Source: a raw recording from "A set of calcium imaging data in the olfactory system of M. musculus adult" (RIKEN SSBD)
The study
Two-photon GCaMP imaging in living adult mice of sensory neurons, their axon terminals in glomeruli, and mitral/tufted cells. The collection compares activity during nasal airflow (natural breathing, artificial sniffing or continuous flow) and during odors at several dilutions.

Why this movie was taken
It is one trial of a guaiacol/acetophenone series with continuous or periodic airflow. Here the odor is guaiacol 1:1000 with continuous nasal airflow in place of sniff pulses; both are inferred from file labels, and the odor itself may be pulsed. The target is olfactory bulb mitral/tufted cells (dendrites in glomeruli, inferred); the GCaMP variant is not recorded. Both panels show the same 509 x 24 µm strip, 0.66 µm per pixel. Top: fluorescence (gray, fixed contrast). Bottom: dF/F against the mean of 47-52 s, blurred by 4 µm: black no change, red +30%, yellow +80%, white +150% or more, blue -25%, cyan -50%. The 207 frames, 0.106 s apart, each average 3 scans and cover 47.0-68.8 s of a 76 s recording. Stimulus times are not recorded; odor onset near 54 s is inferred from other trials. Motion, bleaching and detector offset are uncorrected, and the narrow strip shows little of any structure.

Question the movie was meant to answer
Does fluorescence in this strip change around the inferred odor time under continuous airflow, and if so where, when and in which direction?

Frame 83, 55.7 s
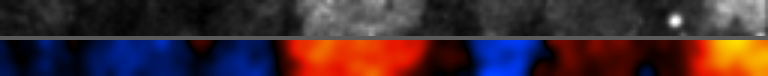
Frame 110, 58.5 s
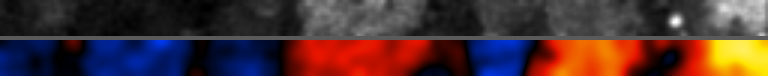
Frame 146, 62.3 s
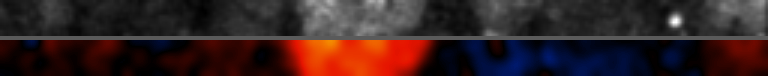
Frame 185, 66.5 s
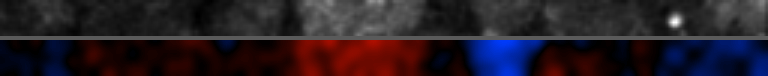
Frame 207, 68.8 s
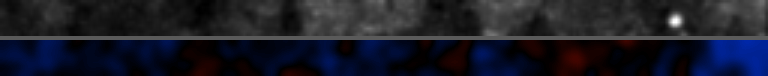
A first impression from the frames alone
Larger patch switches to a sustained after-response that builds after the last volley and outlasts it by several seconds. When the cycling stops near 60.5 s the larger patch does not fall. It becomes continuously active. In the kymograph it is strongest at about 61-63 s, above its last odor-period peaks, which had weakened by 59.4-60.0 s, and it fades only by about 68 s. Removing the interruptions explains the loss of troughs but not the further build over about 1 s. Inference: release from accumulated inhibition, persistent firing of external tufted cells, or slowly clearing odor acting on a high-affinity receptor. The other strongly excited tufts are near or below baseline by then, so residual odor would have to drive this glomerulus selectively.

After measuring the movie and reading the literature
One odor patch stays active after odor ends
In a mouse smelling pulsed guaiacol, one small patch of the brain's first smell-processing area dips with the pulses, then stays more active than its odor-period average for several seconds after the last pulse, in four of four guaiacol recordings of what appears to be the same place.

One glomerulus-sized patch stays active after guaiacol pulses stop, but the first reader's extra 'build' does not survive in this movie. Sensory-axon imaging, the stated refuting test, could not be run, so cause is inference.

In movie 93 the patch dips as its pulsed neighbour peaks (r = -0.93), averaging about +0.4 dF/F. After the last pulse at 60.2 s it climbs from +0.13 to +0.70 in about 0.3 s, peaks at +0.80, halves about 5 s after the pulse and reaches baseline near 68 s. The plateau mean exceeds every cycle mean, 8 of 8, in 4 of 4 guaiacol trials. With acetophenone 1:100, one trial, the patch is suppressed and leaves only a small after-rise.

Does the plateau exceed what removing the dips would give? In 2 of 2 continuous trials, no: the estimated pulse-free level is 0.76 and 0.88, the plateau 0.72 and 0.77. In 2 of 2 periodic trials, yes: 0.33-0.39 against 0.57 and 0.54, though that estimate depends on lag. Averaging three scans also clips cycle peaks, so plateau-over-peak comparisons favour the plateau.

A linear slow input or slow indicator predicts almost no tail and fails in 4 of 4 trials; a saturating slow input is not excluded. My account is sustained odor-specific excitation, chopped by a pulse-locked negative effect and unmasked when pulses end. It suits the continuous trials; the periodic trials need some further release or change in coupling. The acetophenone trial argues against rebound alone, but it is one trial with another odor. Low sniff modulation in the plateau looked like proof of tonic firing, but it persists after the plateau is gone, so it is weak. Whether the drive is odor held in mucus or firing within the bulb is undecided, and whether the dips are synaptic or sensory is untested.

Drift, saturation and duplicated frames do not explain it. Display smoothing, gamma and unsubtracted offset change sizes, not the time course. All trials appear to be one field (strip correlation 0.97 or above after alignment): one glomerulus, probably one animal.

Post-odor activity is known. The nearest paper opened, PMC13066794, reports glomerular OFF responses and long afterimages in mouse mitral/tufted dendrites; PMC8059884 reports slowly returning glutamate input. Two likely closer precedents, and the source paper, were not readable. What remains as new is one pulse-chopped example and, in 2 of 2 periodic trials, opposite after-odor changes in sniff locking of neighbouring glomeruli.

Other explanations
A. Release or rebound from accumulated inhibition as the main cause (25%, raised). For: jump within 0.3 s; dips with the pulses; in 2 of 2 periodic trials the plateau exceeds the pulse-free level. Against: in acetophenone movie 89 the patch is held down (mean -0.27, minimum -0.43) yet afterwards averages only +0.02 to +0.16. That is one trial, another odor and strength, so it weakens but does not exclude this.
B. Odor lingering in air or tubing (10%). Against: the 555-635 tuft is near baseline within 0.3 s of its last peak in the continuous trials. For: far-right tail of about 3.5 s; low sniff modulation is not decisive. Half-decay 5.0, 5.3, 5.0 and 3.9 s (93, 94, 96, 95) shows no clear dependence on airflow mode, but flow rates are unknown.
C. Brain-state or airflow change at odor end (3%). Against: neighbours move in different directions; 4 of 4 trials.
D. Raw-data handling (2%). Narrow strip: out-of-plane tissue unseen. Three-scan averaging (0.106 s) clips peaks of the 0.6 s cycle, so true cycle peaks may equal or exceed the plateau; this further weakens the 'build' but cannot make a 5 s plateau. Gamma, smoothing and unsubtracted offset alter dF/F sizes, not order. The excerpt ends at 68.8 s, so later undershoot is unseen. An indicator ceiling could hide a higher plateau.

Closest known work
Nearest: PMC13066794 (opened, passages read). Mouse mitral/tufted glomerular dendrites, OFF responses after odor and odor information lasting 10 s or more; proposes release from local inhibition and says sensory activity largely ceases after offset. Same: glomerular post-odor activity. Differs: single 1-5 s presentations and populations whose ON and OFF patterns are inverted; this glomerulus is net excited during odor and more so afterwards. Left as new: one pulse-chopped example.
PMC8059884 (opened, passages): glutamate onto mitral/tufted dendrites, including prolonged increases returning slowly after offset in particular glomerulus-odor pairs. Same slow return; points to the input. Differs: no step at the end of a train in the passages read.
PMC6597857 (opened, passages): some mitral responses outlast sensory input; intrinsic bursts or external tufted excitation suggested. Differs: single inhalations.
PMC3578271 (opened, passages): juxtaglomerular OFF cells, tested with three durations; transient.
PMC6397952 (opened, passages): mitral/tufted cells sensitive to concentration change; sniff timescale.
Patterson et al. 2013 (PMC3761593, not open) and Matsumoto et al. 2009: titles seen only in reference lists; likely closest precedents, unread.

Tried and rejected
Rejected: drift, saturation and duplicated frames; bleaching (cannot produce a rise then return); slow GCaMP decay; linear summation in 4 of 4 trials. 'Further build' as a separate process: not needed in 2 of 2 continuous trials, still needed in 2 of 2 periodic trials. My first regression for the periodic trials let the lag run free and chose a positive relation at 2 frames (intercept near 0); fixed lags in a check replace it, and the choice of lag matters there (intercept 0.13-0.15 at lag 1). Smaller patch suppressed by the plateau: correlation only (r -0.5 in 2 movies). Scaling with pulse number: not testable, always 10 pulses.

